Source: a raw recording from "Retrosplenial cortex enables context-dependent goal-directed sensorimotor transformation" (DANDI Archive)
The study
Thirsty head-fixed mice learn to lick for water within 1 s of a 3 ms single-whisker deflection, but only in one of two background noises, which alternate every 20 trials; licking after a 10 ms tone is always rewarded. The authors ask how context changes the flow of cortical activity from sensation to movement.

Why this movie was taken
One of many recordings, not chosen for what it shows. Widefield dF/F of the left dorsal cortex through the skull, awake male; GCaMP6f in layer 2/3 excitatory neurons (line inferred): brighter means more population calcium, though blood volume also alters brightness. One panel; anterior right, lateral up, midline at bottom; top right corner is outside the brain. Approximate atlas positions (x from left, y from top, %): whisker S1 (36,42), whisker S2 (34,26), auditory (26,18), tongue/jaw S1 (61,41), tongue/jaw M1 (74,52), anterolateral motor (80,66), whisker M1/M2 (70,81), retrosplenial (43,90). Events: 2.9 s whisker deflection, pink noise (unrewarded), no lick; 10.6 s whisker deflection, lick ~11.1 s, no water; 19.4 s no-stimulus trial, no lick; 29.7 s tone, brown noise (whisker rewarded), lick after clip. Other movements unlisted. 0-29.85 s, 0.15 s per frame (15 raw frames averaged), smoothed; each pixel's 25th percentile subtracted; -1% black to +3% white; no haemodynamic, motion or bleaching correction. Pixels 27.8 µm, enlarged 2x; cells unresolved.

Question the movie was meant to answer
Does dorsal cortical brightness change around the whisker, tone and no-stimulus trials and licking, and if so where, when and in what way?

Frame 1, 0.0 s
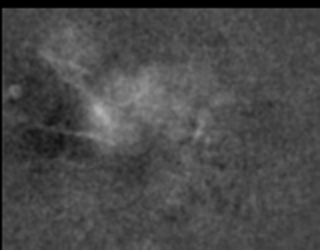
The dorsal cortex works as a linked sensory-to-motor sheet. Whisker deflection reaches S1 by way of brainstem and thalamus, and S1 excites S2 and whisker motor cortex. Tones drive auditory cortex, while anterolateral and tongue/jaw motor areas help plan and execute licking. Layer 2/3 excitatory neurons carry much of this cortico-cortical traffic; when they fire, calcium enters and GCaMP6f brightens, so each patch sums many cells and their processes. The experiment asks where context acts: the same brief deflection should prompt licking in one noise and be ignored in the other. The coming trials offer single examples, not averages.

No listed stimulus has occurred yet, but the cortex is not uniformly quiet. Whisker S1 and the somatosensory cortex just anterior to it stand roughly 1% above their low baseline, with weaker elevation near auditory cortex, while posterior cortex medial to it, probably visual, sits below baseline. Frontal motor areas and retrosplenial cortex are near baseline. This regional pattern probably reflects spontaneous activity or unlisted whisking or facial movement. The narrow streaks bordering and crossing the bright region look like vessels, so blood volume or slight brain motion contributes there, and one frame cannot show whether the activity is rising or fading.

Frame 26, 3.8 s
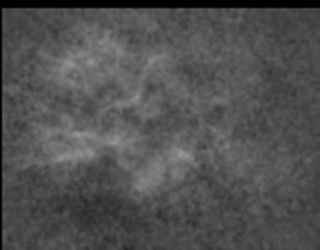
The unrewarded whisker deflection at 2.9 s probably engaged the somatosensory network without leading to a lick. By 3.0 s compact foci of about 1% or less stood in whisker S1 and toward S2. By about 3.2 s a band through both areas had brightened to roughly 2%, continuing into cortex medial and anterior to S1, probably trunk or limb somatosensory cortex, which peaked at 3.3 s. Whisker motor cortex rose only faintly. By 3.8 s the band had mostly faded, leaving a weak medial patch. The fast start in whisker areas fits layer 2/3 calcium: in mice with a calcium-insensitive marker, such deflections evoked no clear response [PMC8285666]. The brief input reached S2 as well as S1, and the later breadth suggests added body movement or arousal.

The deflection fell in a brief lull after ongoing activity. Posterior, probably visual, cortex had brightened by 1.8 s together with a patch near auditory cortex, and S1 and medial cortex were raised at 2.5 s, but by 2.85 s both S1 and posterior cortex had dropped slightly below baseline. Visual cortex was thus already falling before the stimulus, stayed low as the band peaked and later recovered, so its drop looks like a spontaneous swing rather than stimulus-driven suppression. One trial cannot isolate context.

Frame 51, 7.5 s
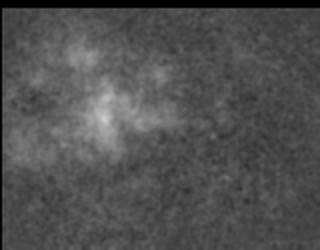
Between stimuli the cortex keeps producing its own regional activity. At 5.0 s, cortex lateral and anterior to whisker S1, probably the nose or mouth part of S1, flared to roughly 2.5%, with weaker rises near auditory cortex and around tongue/jaw cortex. An unlisted facial movement or touch could explain this, as could a spontaneous event.

By 5.7 s the same orofacial patch had fallen to about -1%, while posterior cortex, probably visual, had risen to about 1.5%. The dip shrank at 6.3 s and was gone by 6.9 s. It may reflect inhibition or a synchronous pause in layer 2/3 firing after the burst; extra blood absorbing light could deepen it, and this recording cannot separate these.

Posterior cortex stayed raised at about 1% or more through most of this time, and from 7.0 s whisker S1 joined it at about 2%, so the two formed one continuous active band, followed by a patch near S2 and auditory cortex. By 7.5 s the posterior part has faded and what remains centres on whisker S1, extending anteriorly. So whisker S1 can reach a level like its post-deflection response without a listed deflection, which weakens attribution of that response to the stimulus alone. Frontal motor cortex is near baseline.

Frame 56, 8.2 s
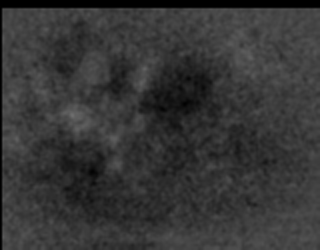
Whisker S1 ends its burst, and layer 2/3 activity falls across somatosensory cortex in a staggered sequence, again without a listed stimulus. At 7.7 s whisker S1 is still active while cortex anterior and lateral to it, probably nose and mouth S1, strengthens to about 1%. By 8.0 s a strip through whisker S1 toward S2 has dropped below baseline while the orofacial patch stays raised; at 8.2 s the anterior part of that patch, toward tongue/jaw S1, collapses to about -0.8%. Cortex medial and posterior to whisker S1 also falls, leaving weak activity just posterior to S1.

The orofacial dip resembles the burst-then-drop of 5.0-5.7 s, but the preceding rise was much weaker and the dip centres farther forward, sharing only about 40% of the tissue that flared then. A brief network pause, perhaps from inhibition or reduced thalamic drive, could produce both. Neighbouring patches switching 0.15-0.3 s apart suggest neuronal calcium more than blood volume, though blood could deepen the lows. Because zero is each pixel's 25th percentile, these dips mean unusually low activity for that site, not necessarily active suppression. Frontal motor cortex shows no comparable burst.

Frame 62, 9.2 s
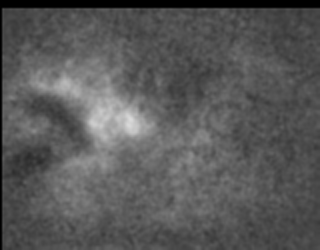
Without a listed stimulus, posterior cortex swings through a rapid pause-burst-pause before activity builds in whisker S1. Between 8.4 and 8.6 s, posterior cortex, probably including visual cortex, falls to about -0.8%, while orofacial S1 recovers from its own dip. Posterior cortex then brightens broadly at 8.7 s, and by 8.9 s a compact zone, probably primary visual cortex, is low again while neighbouring areas stay raised. That respect for an areal border favours locally synchronised layer 2/3 firing, with withdrawn excitation or inhibition afterwards. The 0.15 s reversals are much too fast for blood volume and fast even for GCaMP6f decay, so slight motion cannot be excluded.

A small focus medial in S1 grows from 8.9 s, and by 9.2 s whisker S1 reaches about 2%, with a band running toward cortex near auditory areas and a weaker rise medial to visual cortex. Self-generated whisking or spontaneous activity could drive this; motor areas rise only faintly. Whisker S1 is thus active again 1.4 s before the next deflection.

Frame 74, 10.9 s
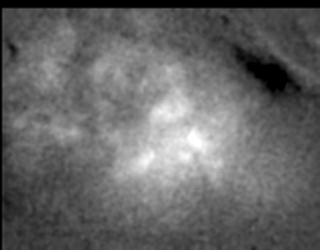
The cortex moves from a spontaneous whisker S1 burst to a brief, local response to the deflection, then within about 0.15 s to a broad state that precedes the lick. Whisker S1 peaks near 3% at 9.4 s without a listed stimulus, then fades as activity shifts into posterior cortex; at 10.2 s a band of roughly 2% joins posterior cortex, whisker S1 and nose and mouth S1. Just after the 10.6 s deflection, whisker S1 forms a compact focus at 10.7 s, probably sensory drive, though weaker than the 9.4 s burst.

By 10.8 s S2, orofacial S1 and limb and trunk S1 have jumped by 1-2%, while tongue/jaw, anterolateral and whisker motor areas climb together to about 1%. By 10.9 s whisker S1 has dimmed, and cortex anterior and medial to it, probably forelimb and hindlimb S1, reaches about 3%. All this precedes the lick at about 11.1 s, so it may combine motor preparation with feedback from movements already under way; the limb emphasis suggests more than licking. A sharp deficit beside the lateral frontal border appears in the same 10.8 s frame. In a calcium-insensitive GFP mouse of this dataset a deficit at that place, with a diffuse brightening of about 0.5%, follows a whisker deflection and a tone just as quickly. The even frontal rise is therefore not purely calcium, whereas the focal S1 peaks probably are mostly neuronal.

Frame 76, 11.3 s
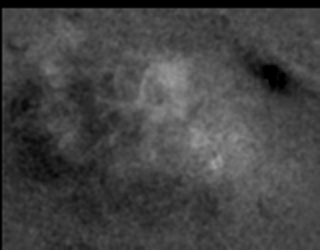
The broad activation is already collapsing as the mouse licks, leaving the mouth-related cortex as the most persistent part. Limb S1 falls from 3% or more to roughly 2% by 11.1 s, about when the tongue comes out, and to about 1% or less by 11.3 s. Since it peaked before the lick, contact feedback from this lick cannot explain that peak; preparation or an accompanying body movement fits better. The fall is compatible with firing dropping sharply and GCaMP6f calcium decaying.

Nose and mouth S1, by contrast, holds at a little over 1%, and weak elevation remains around tongue/jaw M1 and just medial to tongue/jaw S1. This probably reflects ongoing orofacial feedback and motor output. Anterolateral motor cortex is only slightly raised.

Whisker S1 is near or below baseline and posterior, probably visual, cortex is below it, so no sustained whisker signal is visible during the lick. The fading lateral frontal deficit suggests that motion or blood effects are also receding.

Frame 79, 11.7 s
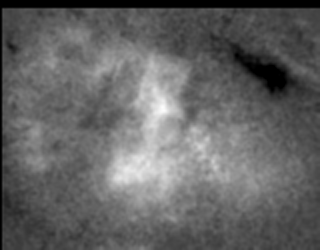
About half a second after the lick, somatosensory cortex mounts a second wave, probably driven by renewed body and face movement. Nose and mouth S1 never fell silent: at 11.4 s its medial edge strengthens to about 1.6%, while whisker S1 stays just above baseline and cortex posterior to it is at about -0.8%. By 11.6 s cortex medial to whisker S1, probably trunk and hindlimb S1, has risen to about 1%. At 11.7 s it exceeds 2%, and a strip joins it to the orofacial border, which is similarly active.

No water was delivered, so reward contact cannot explain this; unlisted licking, or a postural adjustment after the unrewarded lick, could. Whisker S1 recovers only to slightly above baseline, arguing against a delayed whisker response. Tongue/jaw and anterolateral motor areas return to about 1%, much as before the lick, so motor output and feedback from moving body parts could both contribute. The lateral frontal deficit deepens again as they rise, so part of the frontal change probably reflects brain motion or blood.

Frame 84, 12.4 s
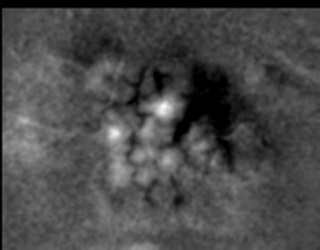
The second somatosensory wave peaks and then appears to draw a blood response. By 11.8 s the orofacial-limb border and probable trunk and hindlimb S1 exceed 3%, with a weaker strip toward limb motor cortex. A compact S2 focus is clearest around 12.0 s. This pattern fits strong feedback from body and face movement, although none is listed; whisker S1 stays weaker, so a delayed whisker response remains unlikely.

From 12.2 s both main patches shrink, probably as firing falls and calcium is cleared. Meanwhile branching vessels darken, together with cortex around tongue/jaw S1, and by 12.4 s S1 is divided into islands. About 1.5 s after the first broad activation, this probably reflects arterioles dilating and the added blood absorbing light; fine bright edges elsewhere suggest some motion too. The islands need not be separate active neuronal groups, and the tongue/jaw deficit cannot be read as silence. The earlier lateral frontal deficit clears within about 0.3 s, favouring motion there over blood.

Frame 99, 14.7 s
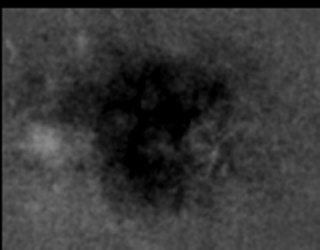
The somatosensory wave ends while posterior, probably visual, cortex, already raised to about 1.5% since 12.0 s, stays active and blood masks S1. Posterior cortex holds roughly 2% from 12.9 to 13.5 s, possibly spontaneous or arousal-related, then drops below 1% by 13.8 s.

The deficit around tongue/jaw S1 reaches the display floor and spreads into limb cortex by 12.8 s. At 13.1 s its frontal margin retreats within 0.15 s, but tongue/jaw and limb S1 stay below baseline until about 13.7 s and the vessels thin only by 14.0 s. Arterioles dilating and then draining, with some brain motion, would explain this: in a calcium-insensitive GFP mouse of this dataset, the same region and its branching vessels darken 1-2.5 s after a lick and clear within about 0.5 s. No layer 2/3 pause is needed here.

A small focus in probable nose or mouth S1, and another near auditory cortex, appear at 14.4 s. By 14.7 s most of S1, including whisker S1, falls to about -1% or lower. Because this drop fills tissue between vessels, low excitatory firing could contribute, but its spread over about 0.7 s does not exclude capillary blood. Frontal motor cortex stays near baseline.

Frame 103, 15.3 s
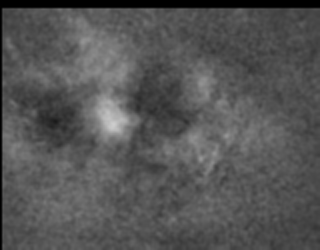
Somatosensory cortex leaves the widespread low state area by area, and whisker S1 rebounds most strongly without a listed stimulus. At 14.8 s the low state still holds most of S1 and reaches cortex behind it, erasing the posterior, probably visual, focus, while small foci flicker in nose and mouth S1. Whisker S1 then climbs from a faint focus at 15.0 s to about 2% at 15.3 s, and a weaker rise of roughly 1% grows through S2 toward auditory cortex. Cortex between whisker S1 and tongue/jaw S1 is the last to recover.

The compact whisker S1 build-up points to layer 2/3 firing. The wider recovery, over about 0.5 s, does not by itself, because calcium-insensitive GFP mice of this dataset show broad recoveries as fast, from blood or movement. The low state followed by a whisker S1 build-up resembles 8.2-9.2 s, suggesting a recurring network rhythm or a bout of self-generated whisking; S2 may be recruited by S1 or by shared thalamic input. Tongue/jaw M1 rises only faintly, and part of posterior cortex is low again as whisker S1 climbs.

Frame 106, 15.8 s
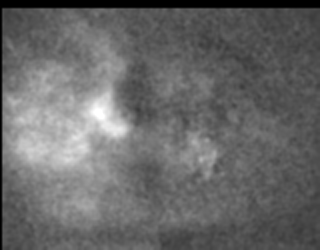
Whisker S1 keeps building and posterior, probably visual, cortex now joins it, with no listed stimulus. The strongest whisker S1 activity shifts slightly posterolaterally and reaches nearly 3% by 15.6-15.8 s, becoming elongated toward the midline side.

The visual dip fills in unevenly: the surrounding cortex is raised at 15.5 s while the centre is still low, then the whole region reaches roughly 1-2% by 15.8 s. Spreading recruitment, or a core that paused longer, would both fit. Filling in from the surround within 0.3-0.5 s, confined to this region, favours layer 2/3 firing over blood volume. Whisking with a rise in arousal could drive both areas, as could a spontaneous network event.

Cortex just anterior to whisker S1 stays low, and foci in probable nose and mouth S1 fade after 15.5 s, so broad orofacial engagement is unlikely. Frontal motor cortex stays near baseline.

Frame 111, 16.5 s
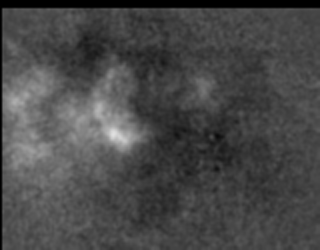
Posterior, probably visual, cortex overtakes whisker S1 in a burst without a listed stimulus, then rapidly falls. A focus at its anteromedial edge, near parietal association cortex, strengthens from 15.9 s and reaches about 3% at 16.1 s. Much of the posterior region follows by 16.4 s, a gradual recruitment that fits excitation spreading through layer 2/3 or shared thalamic drive, perhaps with rising arousal. A dimmer seam separates this focus from S1, consistent with an areal border or a vessel.

Whisker S1 activity meanwhile concentrates at its medial edge, probably reaching trunk S1, and remains at about 2-2.5% at 16.5 s. Posterior cortex instead drops from roughly 3% to 1% within 0.15 s, suggesting that its firing stopped nearly together; that is fast even for GCaMP6f decay, so motion may contribute.

Cortex between S2 and auditory cortex falls slightly below baseline, as does limb S1. Tongue/jaw S1 shows only a weak rise laterally, and frontal motor cortex stays near baseline, so strong licking-related engagement is unlikely.

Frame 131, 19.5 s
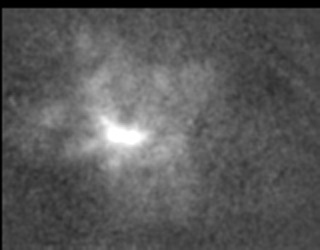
Around the no-stimulus trial, somatosensory cortex fires its own intense event, so neither a whisker deflection nor a tone is needed for a large response. At 19.2 s, before the nominal trial time, a focus in medial S1, probably trunk cortex bordering whisker S1, already reaches about 2%. By about 19.4 s it saturates near 3%, and at 19.5 s weaker activity of about 1% extends through whisker S1 to tongue/jaw S1 and medially. The event therefore began independently of the trial. The same site was active at 16.5 s, suggesting a recurrent local circuit or repeated body movement. Anterolateral motor cortex stays near baseline, consistent with the absence of a lick.

Before this, whisker S1 bursts again at 17.0 s (about 3%), with cortex toward S2 and auditory areas. S1 then falls to about -1% by 17.9 s while posterior, probably visual, cortex stays raised. Cortex around posterior whisker S1 recovers to about 1.5% by 18.5 s and stays active while posterior cortex falls to about -0.8% at 18.8 s. These opposite changes in neighbouring areas favour layer 2/3 firing, although blood or movement could shape the broad trough.

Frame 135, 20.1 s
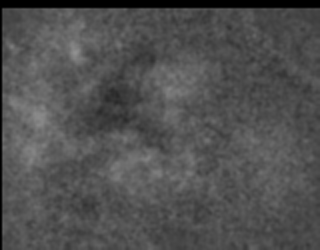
The event at medial S1 spreads through body-related somatosensory cortex, then dies out within half a second. At 19.6 s the trunk site is still saturated, and cortex medial and anterior to it, probably trunk and hindlimb S1, jumps from about 1% to roughly 2.5%. A curved strip along posterolateral whisker S1 into S2 brightens at the same time to about 2%. Feedback from an unlisted trunk or limb movement could recruit S1 and S2 together, although local spread through layer 2/3 connections would also fit.

The strip and the original medial site weaken by 19.8 s, while trunk and hindlimb S1 hold above 2%; then these too fall to about 1% within 0.15 s. By 20.1 s medial S1 is below 1%, a fall compatible with firing stopping and GCaMP6f calcium clearing. Whisker S1 goes slightly below baseline, another dip after activity, perhaps inhibition or an early blood contribution. Cortex around tongue/jaw S1 stays weakly raised, and lateral posterior cortex rises to about 1%. Frontal motor cortex lifts only faintly, matching the absence of a lick.

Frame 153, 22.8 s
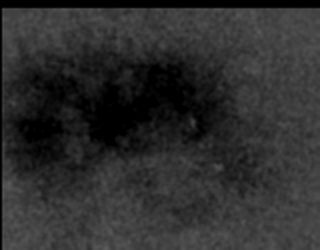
Somatosensory and posterior cortex cycle through a low state, a strong rebound and a deeper low state without a listed stimulus. By 20.6 s whisker S1 and cortex behind it fall to about -0.8%. At 21.0 s anterior S1 has recovered and an arc near S2 and auditory cortex is raised, while posterior whisker S1 and probably visual cortex stay low.

By 21.5 s posterior cortex has rebounded to about 2%, and two foci, at the anteromedial edge of whisker S1 and in probable nose or mouth S1, exceed 2%. The orofacial focus saturates near 3% at 21.6-21.8 s, with a weaker focus of about 1.5% between anterolateral and whisker motor cortex, then falls by nearly 2% within 0.15 s. By 22.1 s it is a dim gap while limb and trunk S1 reach about 2%, so activity passes from face to body cortex, perhaps with an unlisted movement. It thins by 22.4 s to an arc from tongue/jaw S1 toward limb and trunk S1.

By 22.8 s most of S1 and lateral posterior cortex are at -1% or below, while far frontal cortex stays near baseline. A shared loss of excitatory drive would fit the slow fluctuations of layer 2/3 neurons in quiet awake mice [PMC6331430], but blood recruited by the rebound could produce a broad fall over 0.45 s too.

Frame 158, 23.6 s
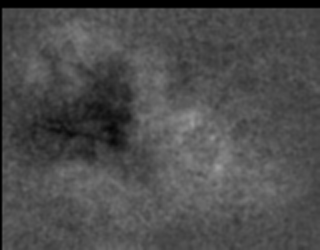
Cortical activity escapes the deep low state from its edges inward, and whisker S1 with the cortex just behind it is last to recover, again without a listed stimulus. By 23.1 s posterior cortex and tongue/jaw S1 have returned toward baseline, leaving a compact low zone over whisker S1 and adjoining nose and mouth S1, which shrinks back to whisker S1 by 23.3 s. At 23.4 s cortex near the auditory area and probable nose or mouth S1 rise to roughly 1-1.5%, with a weaker strip toward limb S1. By 23.6 s those patches have faded to under 1%, while weak elevation spreads through limb S1 toward motor cortex.

At 15.3 s whisker S1 rebounded most strongly, so the order of recovery is not fixed; different thalamic drive or an unlisted facial movement could set it. Posterior cortex just behind whisker S1 briefly deepens again to about -1% at 23.4 s. Dark vessels running into the low zone suggest that blood contributes to its persistence, but the sharply local, opposite changes around it within 0.15 s favour neuronal firing there.

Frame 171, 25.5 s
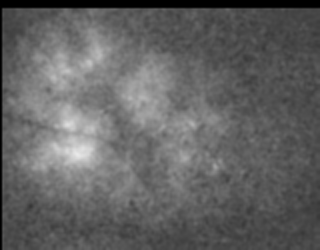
Layer 2/3 activity now passes between posterior, whisker and auditory cortex with no listed stimulus. By 23.9 s the deep low state has lifted, and the anteromedial edge of whisker S1 flares to about 2.5%. The low zone fills within 0.3 s while a vessel stays dark, so neuronal recovery probably outweighs blood in ending it.

The flare is gone by about 24.2 s and that site is below baseline, another burst-then-drop. A focus behind whisker S1, at the border with probable visual cortex, instead emerges at 24.2 s, peaks near 2% at 24.3 s and fades through 24.6 s between low flanks, so neighbouring circuits are not locked together.

By 24.9 s auditory cortex exceeds 2%, without a listed tone. An unlisted sound, the ongoing noise or a spontaneous event could drive it. As it wanes, probable visual cortex rises to about 2.5% at 25.5 s, and cortex just anterior to whisker S1 to about 1.5%. Frontal motor cortex stays near baseline, making strong licking-related engagement unlikely.

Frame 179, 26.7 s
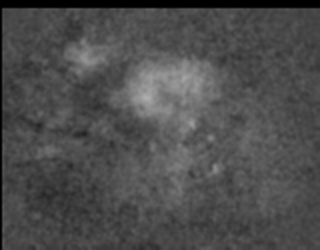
Layer 2/3 activity moves forward as a wave from visual toward face cortex, with no listed stimulus. Probable visual cortex and a band near auditory cortex strengthen at 25.6 s, while cortex just anterior to whisker S1 loses its 25.5 s rise. By 25.9 s the posteromedial part of whisker S1 exceeds 3%. The active front then crosses whisker S1, reaching probable nose and mouth S1 at about 2% by 26.3 s, and by 26.7 s a patch of roughly 1-1.5% spans that cortex to the tongue/jaw S1 border.

Its gradual shift between neighbouring areas fits spread through horizontal connections or staggered thalamic drive, as in spontaneous cortical waves reported elsewhere; a sequence of whisker then face movements could also produce it. Behind the front, whisker S1 and posterior cortex fall slightly below baseline, probably as firing pauses, though a darkening vessel indicates some blood contribution. A focus between S2 and auditory cortex persists. Frontal motor cortex lifts only faintly around 26.3 s.

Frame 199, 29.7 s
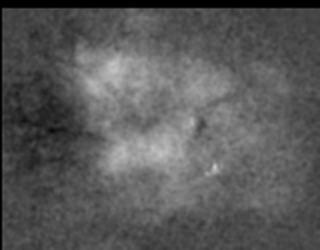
Auditory cortex falls into its deepest and longest low state. Between 26.7 and 27.0 s its fluorescence drops to -1% or lower, holds there for about a second, and is still near -0.6% at 28.7 s. The pink noise present earlier has become brown by the tone, so the drop may reflect layer 2/3 neurons losing drive around that switch, but its timing is not listed. The abrupt onset confined to this area suggests reduced firing, while blood could prolong it.

Somatosensory cortex stays active meanwhile. Limb S1 rises to about 1.5% at 26.9 s as the orofacial patch fades, and at 28.4 s trunk and limb S1 reach about 2%, with a weaker rise in lateral whisker S1. At 29.3 s foci ring whisker S1 while probable visual cortex falls to -1% or below, echoing the opposition after the first deflection; shared arousal or movement could drive both. By 29.7 s S2 with lateral S1, and probable trunk and hindlimb S1, reach roughly 2%, and tongue/jaw S1 and frontal motor areas rise more weakly.

Activity near auditory cortex also recovers to under 1%, but one frame at tone onset, on an already rising network, cannot isolate a tone response. The breadth suggests body and face movement, perhaps with preparation for the later lick.

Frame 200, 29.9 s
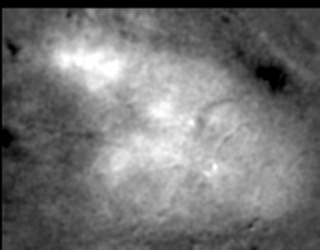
Auditory cortex now mounts the clearest stimulus-timed response in the movie. Within about 0.15 s of the tone, a patch spanning auditory cortex and S2 rises by 1.5-2.5% to saturate near 3%, the largest increase lying at posterior auditory cortex, behind the earlier S2 focus. Thalamic auditory input exciting layer 2/3 probably explains this, although S2 was already rising and auditory cortex exceeded 2% at 24.9 s without a listed tone.

Activity also becomes broad before the later lick. Probable nose or mouth S1 gains a focus near 3%, limb and trunk S1 strengthen, and tongue/jaw M1, anterolateral and whisker motor cortex climb together to roughly 1.3-1.8%, above their 10.8-10.9 s level. Sound-triggered arousal, lick preparation or movement already under way could each contribute. Whisker S1's centre stays comparatively weak, and visual cortex recovers toward baseline. The lateral frontal deficit returns in this frame with paired vessel edges. In a calcium-insensitive GFP mouse of this dataset a tone is followed as quickly by a deficit there and a diffuse rise of about 0.5%, but no focal auditory patch. The diffuse frontal rise is therefore not purely calcium, whereas the auditory/S2 patch probably is.

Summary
Whisker and tone signals reach sensory cortex through thalamus, then spread through layer 2/3 circuits toward areas that organise licking. Here those inputs met an already active network. The unrewarded deflection (2.9 s) arrived in a brief lull and was followed by whisker S1 and S2 foci, then a band into body S1, and no lick. The second deflection (10.6 s) was followed by a weak whisker S1 focus, then from 10.8 s by strong probable limb S1 activity with weaker, even motor elevation, before the lick at about 11.1 s. A second somatosensory wave peaked at 11.8-12.0 s, followed by darkening vessels, probably from added blood. Without listed stimuli, areas repeatedly burst and fell, as in nose and mouth S1 at 21.6-21.9 s and across most of S1 at 22.8 s. Probable trunk S1 saturated around the no-stimulus trial, having started by 19.2 s, before it, and a wave moved from visual toward face cortex (25.6-26.7 s). The tone was followed by an auditory/S2 surge and broad frontal elevation (29.9 s).

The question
Partly. Brightness changes around every trial, but timing and place single out only some responses. The tone is clearest: auditory cortex and S2 saturate near 3% within about 0.15 s (29.7-29.9 s), although S2 was already rising. The whisker S1 foci at 3.0 and 10.7 s are compatible with sensory drive, but unprompted S1 bursts at 9.4, 15.8 and 17.0 s match or exceed both. Broad limb, face and weaker motor activity precedes the lick (10.8-10.9 s) and fades at 11.3 s. In another recording of this mouse a similar limb and trunk wave follows a whisker deflection without a lick, so it is not specific to licking. The large 19.2-19.8 s event began before the no-stimulus trial. Diffuse frontal rises cannot be read as pure calcium, because a calcium-insensitive GFP mouse shows about 0.5% after stimuli. Single trials, unlisted movement, brain motion and uncorrected blood signals prevent conclusions about context.

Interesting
First, brightness falls across much of S1 within about 0.5 s, then returns in varying order: whisker S1 rebounds most strongly at 15.3 s but recovers last after 22.8 s. Shared loss of thalamic or arousal drive could explain this, but GFP mice show broad falls as fast, so speed alone does not prove a firing pause. The sharply local, staggered recoveries are better evidence for firing. Recordings of spikes, pupil and whisking, with haemodynamic correction, would test it.

Second, limb S1 peaks before the 11.1 s lick while whisker S1 is weaker. The mouse may recruit its whole body before licking, or limb feedback may come from movement already under way. I am confident of the order in this trial but not its cause; paw and jaw video over many licks, plus limb S1 silencing, could separate these.

Third, a dark lateral frontal deficit appears at 10.8, 11.7 and 29.9 s, with each broad activation. The same deficit appears in a GFP mouse within about 0.2 s of a deflection and a tone, so it is almost certainly not neuronal silence. Movement probably shifts the brain or a vessel there, though local blood change is possible; image registration and calcium-independent illumination in this mouse would separate them.

